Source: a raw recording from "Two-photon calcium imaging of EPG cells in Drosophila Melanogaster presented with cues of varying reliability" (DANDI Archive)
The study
The authors image EPG (head-direction) neurons in head-fixed Drosophila walking on an air-supported ball, with a visual stripe and/or wind as direction cues, to ask how cue reliability shapes the head-direction signal and how cues are combined and learned.

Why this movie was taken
It is one of many recordings, from the block with wind alone, in closed loop (the wind moves with the fly's own turns), before stripe and wind were paired. Adult female, fly 39, 60D05/GCaMP7f; brighter means more calcium, a proxy for activity. The protocerebral bridge runs across the frame; each half maps the full circle of directions. Top: fluorescence, mean of 12 planes. Bottom: rise above each pixel's 20th percentile in this clip; leftover brain movement also shows there. 183 frames, 0 to 59.48 s, about 0.33 s apart, each averaging 3 volumes; rotated 90 degrees, motion-corrected in plane, smoothed, fixed contrast; scale not recorded. The excerpt had the most turning of three random stretches. Recorded heading (cumulative degrees, not shown in the frames): 0 at 0 s, -18 at 13.5 s, -41 at 16.5 s, 44 at 24 s, 5 at 28.5 s, 36 at 39 s, -20 at 40.5 s, -53 at 49.5 s, -25 at 58.5 s.

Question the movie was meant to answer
Where along the bridge is EPG activity, and does its position or strength change over time or with the fly's heading when wind is the only cue?

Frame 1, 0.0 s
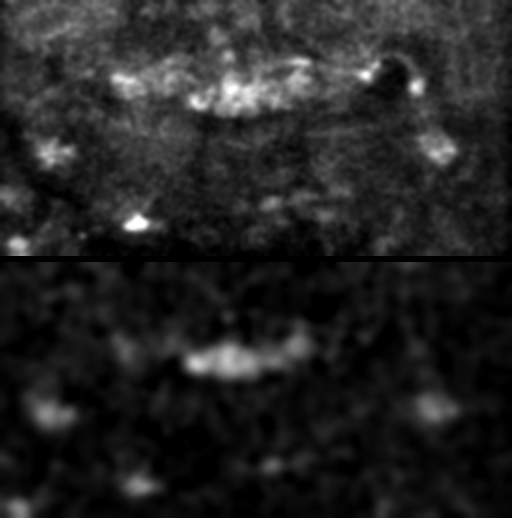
EPG neurons are the fly's compass cells. Their dendrites tile the ring-shaped ellipsoid body, where recurrent excitation and broad inhibition are known to sustain one bump of activity, and their axons carry that bump to the protocerebral bridge. Each half of the bridge repeats the circle, so one heading normally produces a peak on each side. In other work, PEN neurons shift the bump as the fly turns, while ring neurons anchor it to sensory cues, with wind arriving from the antennae. Here wind is the only external cue and moves with the fly's own turns, so the experiment asks whether wind, together with self-motion signals, keeps the bump tied to heading.

At the start the EPG population is already active in an organised pattern. Calcium is raised most in the medial bridge, straddling the midline, with weaker rises at both down-curving outer ends and little between. This fits a single compass bump: the innermost and outermost EPG glomeruli represent neighbouring directions, so a bump at that junction should light both. The outer patches are probably the bridge's lateral ends, though the frame cannot confirm it. The lower, separate bright spots may be other labelled structures. One frame cannot show which heading this position encodes, because the bump's offset from heading differs among flies.

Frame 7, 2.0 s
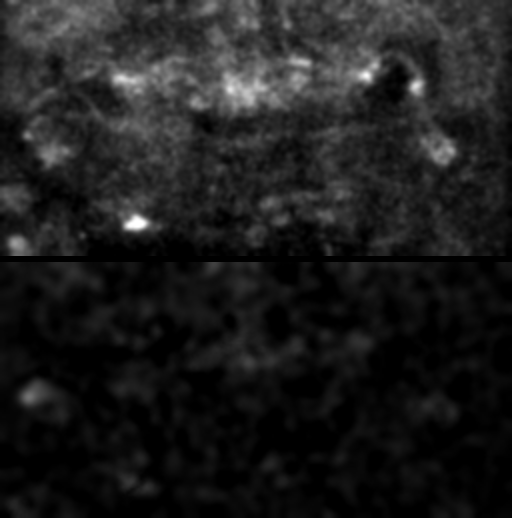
The EPG bump holds its place for 1.6 s while losing about 40% of its strength. The medial bridge stays the most active region, its rise narrowing toward the midline as the flanking and lateral patches fade. The fly's listed heading changes by only 13 degrees over the first 1.5 s, less than a third of a glomerulus, so a bump kept in place by recurrent excitation is what should be seen.

The bump then loses about two-thirds of its remaining calcium within one frame, by 2.0 s, and no peak appears elsewhere along the bridge, so this is a loss of signal, not a rotation. It falls just as the fly stops turning, with heading nearly constant between 1.5 and 3.0 s. Compass activity has therefore probably fallen with the drive to the ring; in other work bump amplitude varies with angular velocity (PMC5440168). A separate spot outside the bridge dims too and haze appears above the midline from 1.3 s, so brain movement may sharpen the drop, but the tissue around the bridge keeps the same texture. The joint fading of medial and lateral patches is weak evidence that they share one bump.

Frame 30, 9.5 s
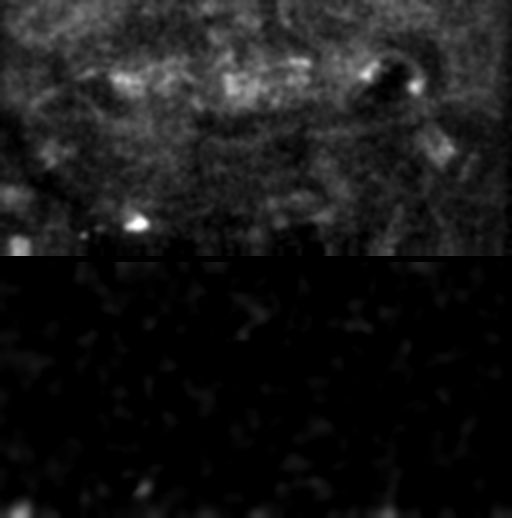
The EPG population stays quiet for these seven seconds, while the fly is not turning: listed heading stays between -14 and -17 degrees from 3.0 to 9.0 s. Low drive to the ring is the likeliest reason that EPG calcium sits near its floor, although walking speed is not given. The bridge and its lateral ends remain recognisable by resting fluorescence, so they have not left the imaged volume, and this strengthens the case that activity really fell after 2.0 s.

No lasting bump re-forms. The one candidate is a faint flicker in the first half's outer column at 5.2 to 5.9 s, about half that column's level at the start. A weak bump could persist unseen, because the rise is measured against each pixel's own low level.

The stronger transient, at 3.3 to 4.6 s, is probably not compass activity. It starts as a streak running from above the bridge into its medial part, then becomes a patch mostly above it, and has largely gone by 5.9 s. Tissue shifting at the midline explains that better than a bump moving between glomeruli.

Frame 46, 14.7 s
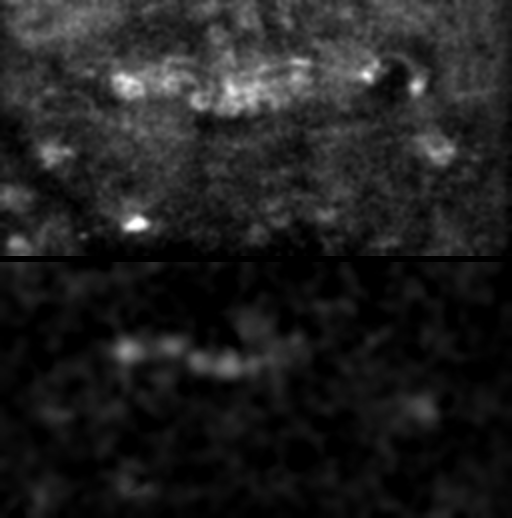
The EPG population wakes up abruptly. The bridge stays at its resting level through 13.7 s, apart from faint midline haze. By 14.7 s calcium has risen in a row of separate patches along one half, from its outer part to the midline, with weaker rises just across the midline and near the opposite lateral end. The beaded spacing follows the bridge and suggests individual glomeruli filling with calcium.

The return falls within the listed heading change from -18 to -41 degrees between 13.5 and 16.5 s. Renewed walking or turning could therefore be driving the ring again, which fits the idea that the quiet period was a low-drive state, though walking speed is not given.

This is not yet a clean compass bump: activity is broad and lopsided rather than a matched peak in each half. The ring may still be settling, or slight tissue movement, suggested by changed texture around the bridge, may distort the balance. No heading-linked shift can be read yet.

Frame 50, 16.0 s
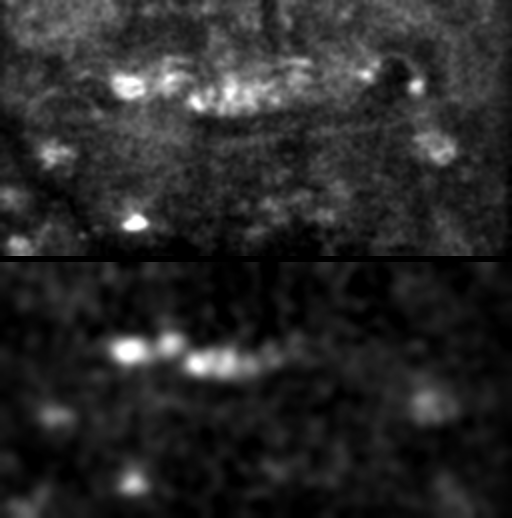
EPG drive keeps building, and it builds unevenly. At 15.0 to 15.4 s calcium spreads across the midline into the near part of the other half while the outer patches of the first half stay modest. By 15.7 s that far side fades, and by 16.0 s the outer patches and the stretch just inside the midline have brightened strongly in the first half. Recurrent excitation with broad inhibition would favour such strengthening of some EPG columns over others, probably as the ring comes out of its quiet state.

This might also be a small bump shift away from the far half, since listed heading goes from -18 to -35 and then -41 degrees between 13.5 and 16.5 s, about half a glomerulus. In the other half the lateral end brightens, and that is where the copy of the first half's inner columns belongs. The outer columns' copy should lie farther in, beside the dark gap, where the rise is only slight, perhaps because that stretch is poorly imaged. A separate spot below the bridge also rises, so movement may contribute, but the small change beside the dark gap argues that much of the rise is calcium.

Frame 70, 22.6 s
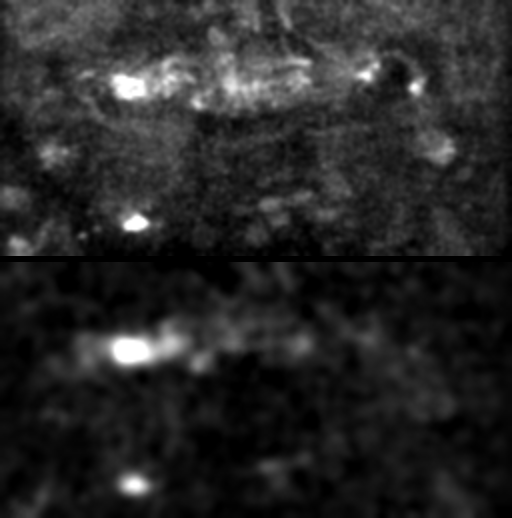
The EPG bump slides outward through the first half while the fly turns. Calcium leaves the columns in order: those just across the midline by 18.3 s, the column beside the midline after a peak near 17.3 s, and the next one out after about 19.0 s. By 22.6 s the outer patch and its inner neighbour dominate, and the dim stretch just beyond them begins to brighten. The outer patch is active throughout, so the trailing edge of the bump shows the slide better than its peak.

The other half moves in parallel: its lateral end fades after about 18.0 s, and faint patches appear farther in by 22.6 s, near the dark gap, where the outer columns' copy belongs (PMC9477501). In other work the two copies sweep along the bridge together like windshield wipers, driven by PEN input (PMC5440168).

Listed heading rises in steps from -41 degrees at 16.5 s to 16 at 22.5 s, a little over one glomerulus' worth, whereas the bump appears to cross two or three columns, so its gain looks high. The flicker of the outer patch and some texture change suggest slight movement too. Whether wind or self-motion drives the slide cannot be separated here.

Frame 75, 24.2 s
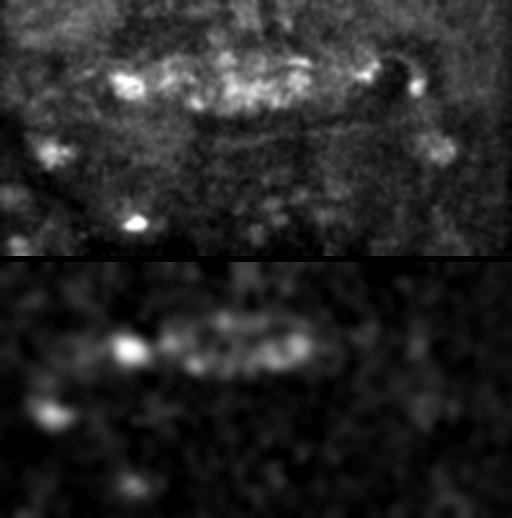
The EPG population is redistributing again: the dominant outer column loses drive while two other regions gain it. That outer patch shrinks and dims steadily from about 23.2 s, and its inner neighbour weakens. Calcium meanwhile spreads over the medial bridge, becoming clearest just across the midline in the other half from 23.5 s, and the down-curving lateral end of the first half brightens, most clearly by 24.2 s.

Because each half repeats the circle in the same order, the lateral end of one half and the inner part of the other represent neighbouring directions. Their joint rise is what one bump would give if it were shifting farther in the direction proposed earlier, as heading reaches its listed 44 degrees at 24 s. PEN input could push it that way.

The old patch persists, however, and the medial rise is broad, so the bump may simply be weakening and widening. The spot below the bridge also dims, so movement probably contributes.

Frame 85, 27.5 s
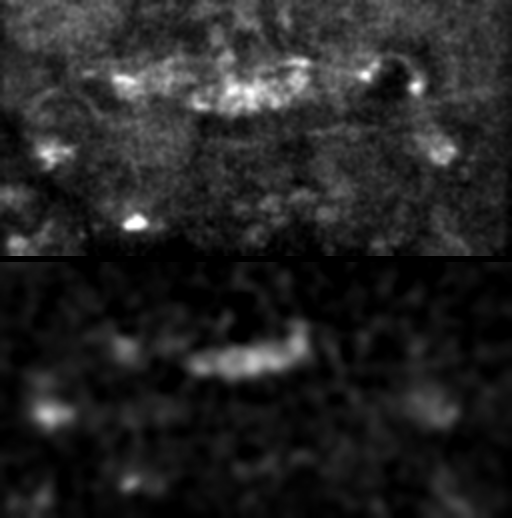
The EPG bump completes its move from the outer columns to the junction of innermost and outermost columns, restoring a pattern close to the one at the start. The outer patch dims throughout, fastest after 25.5 s, and has lost most of its calcium by 26.8 s. The first half's lateral end stays active and the opposite one rises faintly. In the medial bridge the far half's inner column leads until about 25 s, and by 27.5 s the brightest part lies closer to the midline.

The bump is therefore still moving the same way, outward in the first half and toward the midline in the other, with both copies lit. It looks like a cross-fade partly because the stretch between the outer patch and the lateral end is very dim at rest, so a peak crossing it would barely show; the inner neighbour fades because the bump has left it.

The fly's listed heading meanwhile turns back, from 44 degrees at 24 s to 34 and then 30 at 27 s. Continued bump motion against this small reversal argues against tight tracking, although calcium lag and momentum within the ring may contribute. The haze above the midline vanishes by 24.8 s, probably movement.

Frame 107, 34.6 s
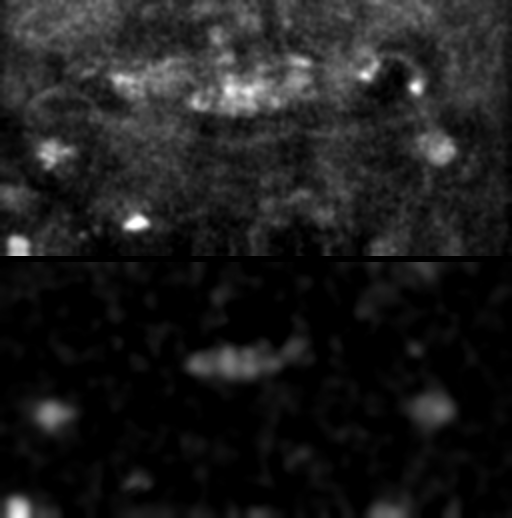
The EPG population holds its bump near the junction of innermost and outermost columns, shifts it a little, and then loses strength as the fly stops turning. The medial band and both lateral ends strengthen together by 29.7 s, stay high to about 32.4 s and fade together by 34.6 s, most steeply after 33.3 s. This shared time course is better evidence than before that the three sites carry one bump.

Within the band the peak moves in order from the far half across the midline, reaching the first half's inner columns by about 31.0 to 31.4 s, while the opposite lateral end gains on its partner. That is a slide of the bump in the same direction as before, and the first half's two outer patches brighten around 32.0 s, as if next in line, then fade by 33.3 s.

Listed heading climbs from 5 degrees at 28.5 s to 29, 34 and 39 at 33.0 s, then holds at 38 at 34.5 s. The shift thus accompanies turning and the dimming follows its end, so falling drive probably explains the loss. New bright structure at the lower edges by 34.6 s suggests movement contributes.

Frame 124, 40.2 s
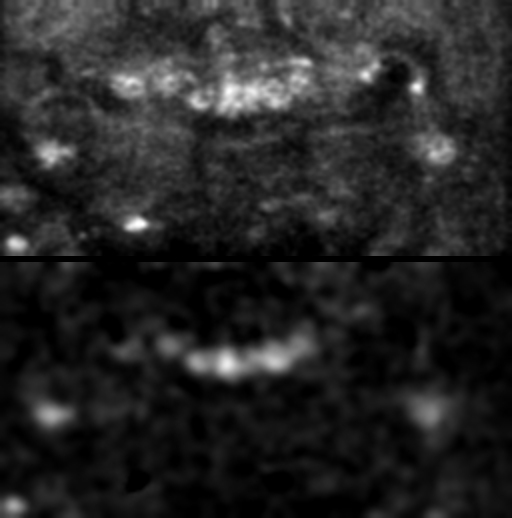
The EPG population falls quiet again while the fly is not turning, then brings back its bump abruptly at the same junction of innermost and outermost columns. Listed heading stays at 36 to 38 degrees from 34.5 to 39 s. The medial band and both lateral ends sink close to resting level by 36.6 s, but a faint residue remains at the medial band and the first half's lateral end, above the floor of the earlier silence and absent from the outer columns. The first stirrings at 39.5 to 39.9 s are at the lateral end and medial bridge, and by 40.2 s calcium is high on both sides of the midline and at both lateral ends, with weaker patches farther out in the first half.

This return falls within the fast listed turn from 36 degrees at 39 s to -20 at 40.5 s, strengthening the link between turning and EPG drive. A weak bump persisting through the pause is now the likelier explanation of the unchanged location: the ring would have kept its place at low gain and been re-amplified. Re-seeding by wind or self-motion cannot be excluded.

The tissue texture changes between 39.5 and 41 s, so movement may exaggerate the jump, but the bridge pattern stands well above it.

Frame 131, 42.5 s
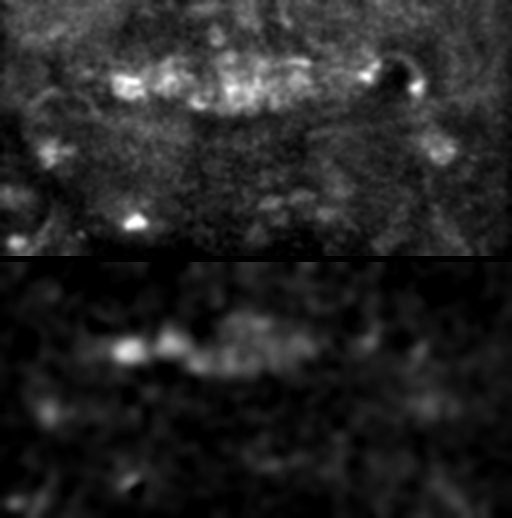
The EPG population shifts its balance from the medial junction to the outer columns of the first half. The medial band and both lateral ends dim together by 40.9 s, as one bump losing strength would. The two outer patches then build from 41.2 s and dominate from 41.8 s, while the medial band stays weak and broad. Both sites are active throughout, so this looks more like a cross-fade than a travelling peak.

The shift comes after the fast turn rather than during a new one: listed heading is -20 degrees at 40.5 s and still -22 at 42.0 s. The bump may be catching up with that turn, through calcium lag or slow settling of the ring, possibly as wind pulls it to a new place. These outer columns were also strong near -41 degrees at 16 s, which fits, but they dominated at 22.6 s too, with heading near 16, so one site covers a wide range of headings and the compass looks only loosely anchored.

No clear matching peak forms in the other half. The spot below the bridge brightens and then gains a dark edge, and haze appears above the midline by 42.5 s, so movement probably distorts the balance.

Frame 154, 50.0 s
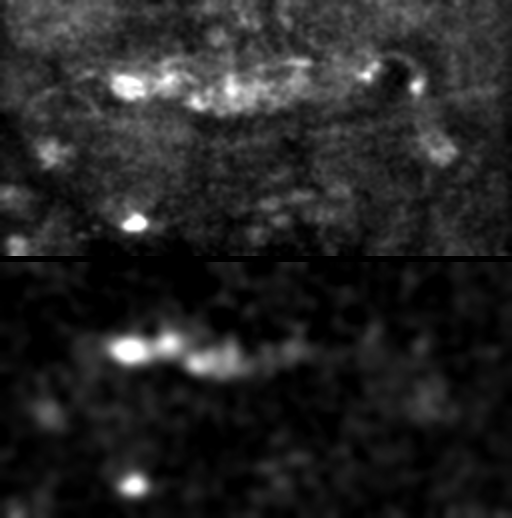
The EPG population now holds its activity in one region, the outer columns of the first half, for more than seven seconds while the fly turns. The outer patch strengthens by 43.1 s and stays the peak, with brief dips near 44.4 and 47.4 s, and its inner neighbour follows. Recurrent excitation probably keeps these columns ahead, while the medial band fluctuates: it broadens across the midline at 48.7 s, then retreats to the first half's inner columns by 50.0 s.

The fly's listed heading goes from -2 degrees at 43.5 s to -41 at 45.0 s and -53 at 49.5 s, more than one glomerulus' worth, yet the peak column does not change. That fits a broad preference of these columns for negative headings, as near -41 at 16 s, but not a compass that follows each turn under wind.

In the other half, the near edge of the dark gap is brighter than during silence, and it lies about where the outer columns' copy should be (PMC9477501). This weak rise is the best candidate partner, in a stretch that is hard to see. The spot below the bridge is bright from 45.1 s and dips with the outer patch at 47.4 s, so some strength changes may be movement or shared activity.

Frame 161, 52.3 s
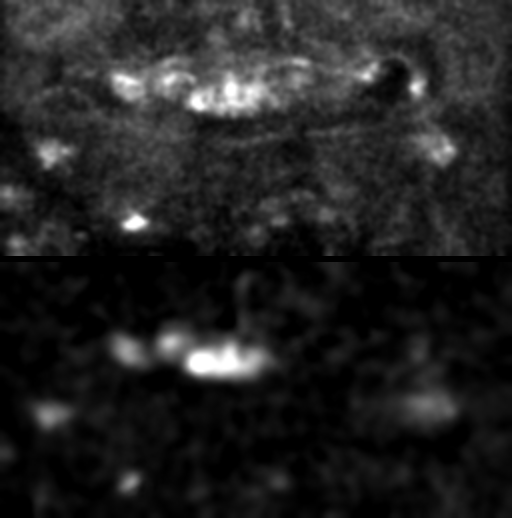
The EPG population hands its activity back from the outer columns of the first half to the medial bridge, slowly at first and then abruptly. The outer patch stays the peak until 51.0 s and fades through 52.0 s. By 52.3 s calcium jumps in the first half's inner columns up to the midline, and both lateral ends rise, the opposite one more broadly. Inner columns of one half and the lateral end of the other represent similar directions, so this is one of the better matched pairs so far.

The fly hardly changes heading meanwhile: -53 degrees at 49.5 s, -46 at 51.0 s and -50 at 52.5 s. A bump shift of more than one column is far more than those few degrees would require, so the change probably arises inside the ring or from a brief turn that the 1.5 s listing misses. The persisting outer patches suggest competing sites exchanging strength rather than smooth rotation.

The spot below the bridge dims from 51.6 s and thin lines appear around the bridge, so movement may add to the change, though the opposite gains and losses argue against a uniform artefact.

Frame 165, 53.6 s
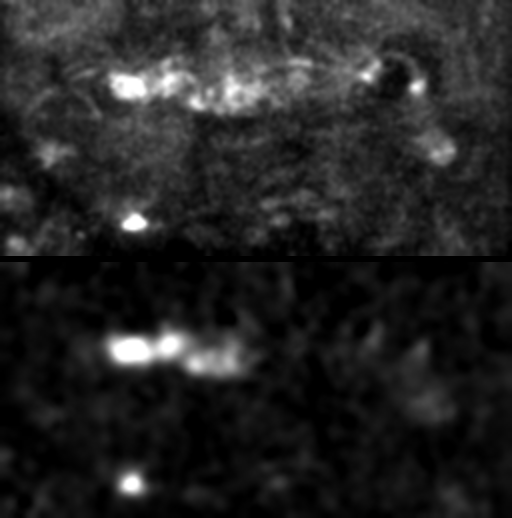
The EPG population shifts its activity back outward, so the medial jump at 52.3 s was a brief excursion rather than a lasting return to the junction. The first half's two outer patches strengthen from 52.6 s and dominate by 53.3 s, while the medial columns fade first near the midline and last beside those patches. The inner of the two outer patches is strongest at 53.3 s and the outermost at 53.6 s. This graded order looks like a bump sliding through neighbouring columns, with PEN input a possible driver. Slow GCaMP decay may stretch the medial fading.

Both lateral ends dim too, the first half's by 53.3 s, as expected if they belong to the medial bump. The partner peak should now move inward in the other half, but only faint streaks appear there, possibly from movement.

The fly's listed heading rises from -50 degrees at 52.5 s to -29 at 54.0 s. The bump also moved outward in the first half while heading rose between 16.5 and 22.5 s, so the direction is repeatable here even though the size is not. The spot below the bridge recovers within one frame, whereas the outer patch builds over several, so movement alone is an unlikely cause.

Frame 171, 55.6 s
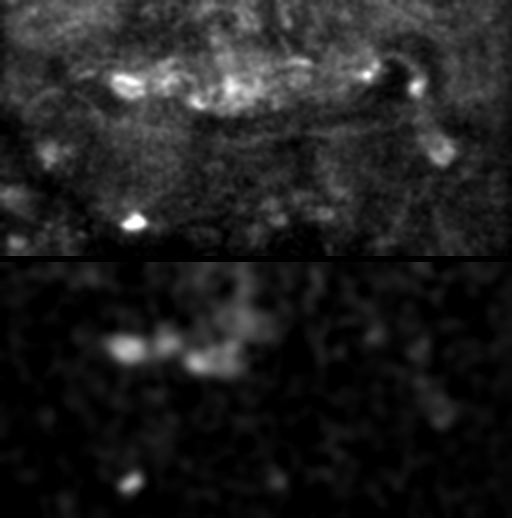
The EPG population keeps its activity in the first half's outer-to-inner columns but gradually loses strength, so this is mainly falling gain rather than a heading shift. The outermost patch dims almost steadily from 53.6 s and its inner neighbour declines with it. The next columns toward the midline flicker and lose least, so by 55.6 s the outer peak is only slightly ahead. That flattening could hide a small inward drift, but no peak travels. The decline lasts about two seconds, longer than GCaMP7f decay alone would be expected to take, so EPG firing is probably easing. Its timing fits the earlier lulls: the fly has stopped turning, with listed heading -29 degrees at 54.0 s and -30 at 55.5 s, so drive to the ring is probably falling again.

The spot below the bridge dims alongside the outer patch, as it has before. It may be a soma or neurite of the same EPG neurons, though shared movement remains possible. The haze growing above the medial bridge from 54.6 s, outside the glomerular row, resembles the earlier midline tissue shift and is probably not compass activity.

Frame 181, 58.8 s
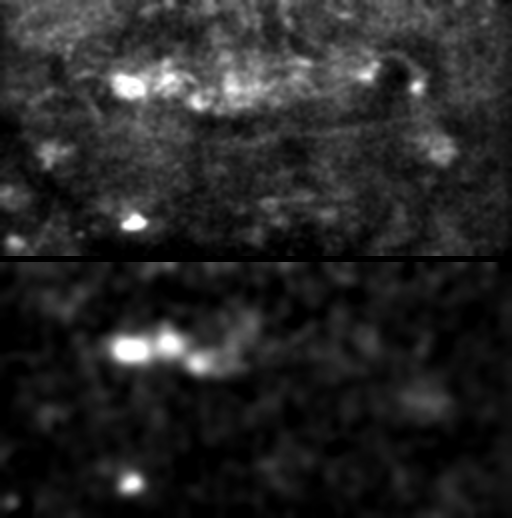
The EPG population sinks to low activity while the fly is not turning and then rebuilds its bump in the same columns of the first half. Listed heading is -30 degrees at 55.5 s and -31 at 57.0 s. The columns nearer the midline fade almost completely by 57.2 s, but the outer patch never quite disappears. Neighbouring columns begin to recover at 58.2 s and brighten strongly by 58.8 s, outermost most. This weakens the earlier suggestion of inward drift. Residual activity there probably let recurrent excitation regrow the bump in place once drive returned, as heading begins to change again, to -25 at 58.5 s.

These columns also led at -22 degrees at 42.0 s, so the junction activity near -20 at 40.5 s was probably the bump lagging a fast turn rather than a second code for the same heading. The stronger argument for a loose offset under wind is that one set of outer columns has led at headings from about -53 to 16.

The spot below the bridge follows the outer patch again, supporting shared EPG activity. The haze above the midline shrinks as the bump returns, so movement may contribute. The other half shows no clear partner peak.

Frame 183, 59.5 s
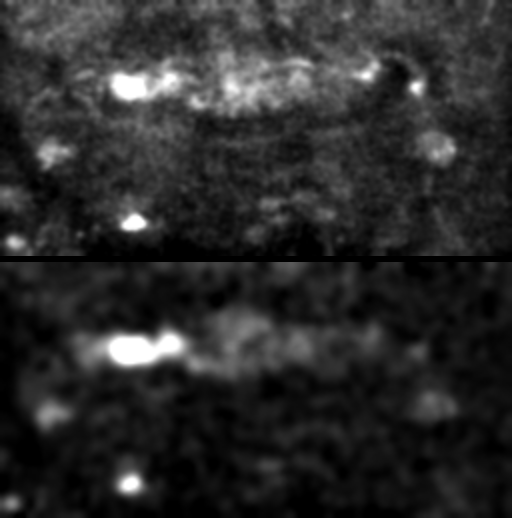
The EPG population concentrates its regrown bump in the outer columns of the first half and edges it outward. The outermost patch grows brighter and broader through 59.5 s while its inner neighbour stays high. The third column, nearest the midline, fades over the same frames, and a weak rise appears just beyond the outer patch. Opposite changes at the two flanks suggest a shift of less than one column rather than gain alone. Broad inhibition trimming the weaker column could also explain this, as could PEN input during a small turn, but no heading is listed after 58.5 s.

A partner bump should move inward in the other half. Calcium does rise there, but faintly and broadly, along with both lateral ends, the haze above the midline and, slightly, the landmarks beside the dark gap. Part of that diffuse rise is therefore probably movement.

Across the clip, the EPG bump changes strength and place repeatedly, but its link to heading under wind alone remains loose.

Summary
EPG neurons form the fly's compass: in other work, a ring attractor in the ellipsoid body holds one activity bump, which EPG axons repeat in both halves of the protocerebral bridge. PEN neurons shift it as the fly turns, and sensory cues anchor it. Here the EPG population began active at the midline and both lateral ends, as expected of one bump at the junction of innermost and outermost columns. It fell quiet from 2.0 to 13.7 s, while the fly was not turning, then woke unevenly. From about 17 to 31 s the bump slid in one direction: outward through one half to its outer columns by 22.6 s, then to the junction by 26.8 s and across the midline. It faded by 36.6 s, again without turning, and reappeared at the junction at 40.2 s during a fast turn. The outer columns led from 41.8 s, apart from a medial excursion at 52.3 s, weakened around 57 s and regrew in place by 59.5 s. Varying drive to the ring, linked to turning, probably explains the strength changes, though brain movement sharpened some.

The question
The movie answers this largely for strength and partly for position. EPG activity clearly changes place: it favours the medial bridge and lateral ends at 0.0 and 34.6 s, one half's outer columns at 59.5 s, and both regions at 16.0 and 52.3 s. Its strength follows turning: the mean rise was about three times larger in 1.5 s windows with at least 5 degrees of turning than in those with 2 degrees or less. Position is tied to heading only loosely. The outer columns mostly led at headings from about -53 to 16 degrees and the junction mostly from 5 to 44, with lags and exceptions. The bump went roughly once round the ring from 17 to 31 s while heading stayed between about -41 and 44 degrees, and it jumped at 52.3 s with almost no turn. Calcium lag, movement and weak partner peaks prevent a firm test, and wind cannot be separated from self-motion cues.

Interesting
1. After the long silence (2.0 to 13.7 s), EPG activity returned broadly and away from its starting junction; after shorter lulls (36.6 to 39.2 s, around 57 s) it returned where a faint residue had remained. The ring's memory may fade when drive stays low, although in flies standing in darkness drift is usually near zero (PMC11537979). Confidence is low, with three cases. Test: relate bump position before and after many pauses to pause length and walking speed.

2. The bump moved farther than the fly turned, and some moves looked like cross-fades. Part of that is visibility: the stretch between the outer columns and the lateral end is dim, and the outer columns' copy falls beside a dark gap, where only a weak rise followed them. The two halves still changed as matched copies wherever both could be seen. Confidence is moderate for the slide and matched copies, low for why the gain was high. Test: image the ellipsoid body and bridge together, faster, with a calcium-insensitive marker.

3. The bright spot below the bridge often followed the outer columns rather than the medial ones, and was bright at 16.0 and 59.5 s but weak at 34.6 s. It may be a soma or neurite of those EPG neurons. Confidence is moderate for the covariation, low for identity. Test: trace it by photoactivation and correlate movement-corrected signals.

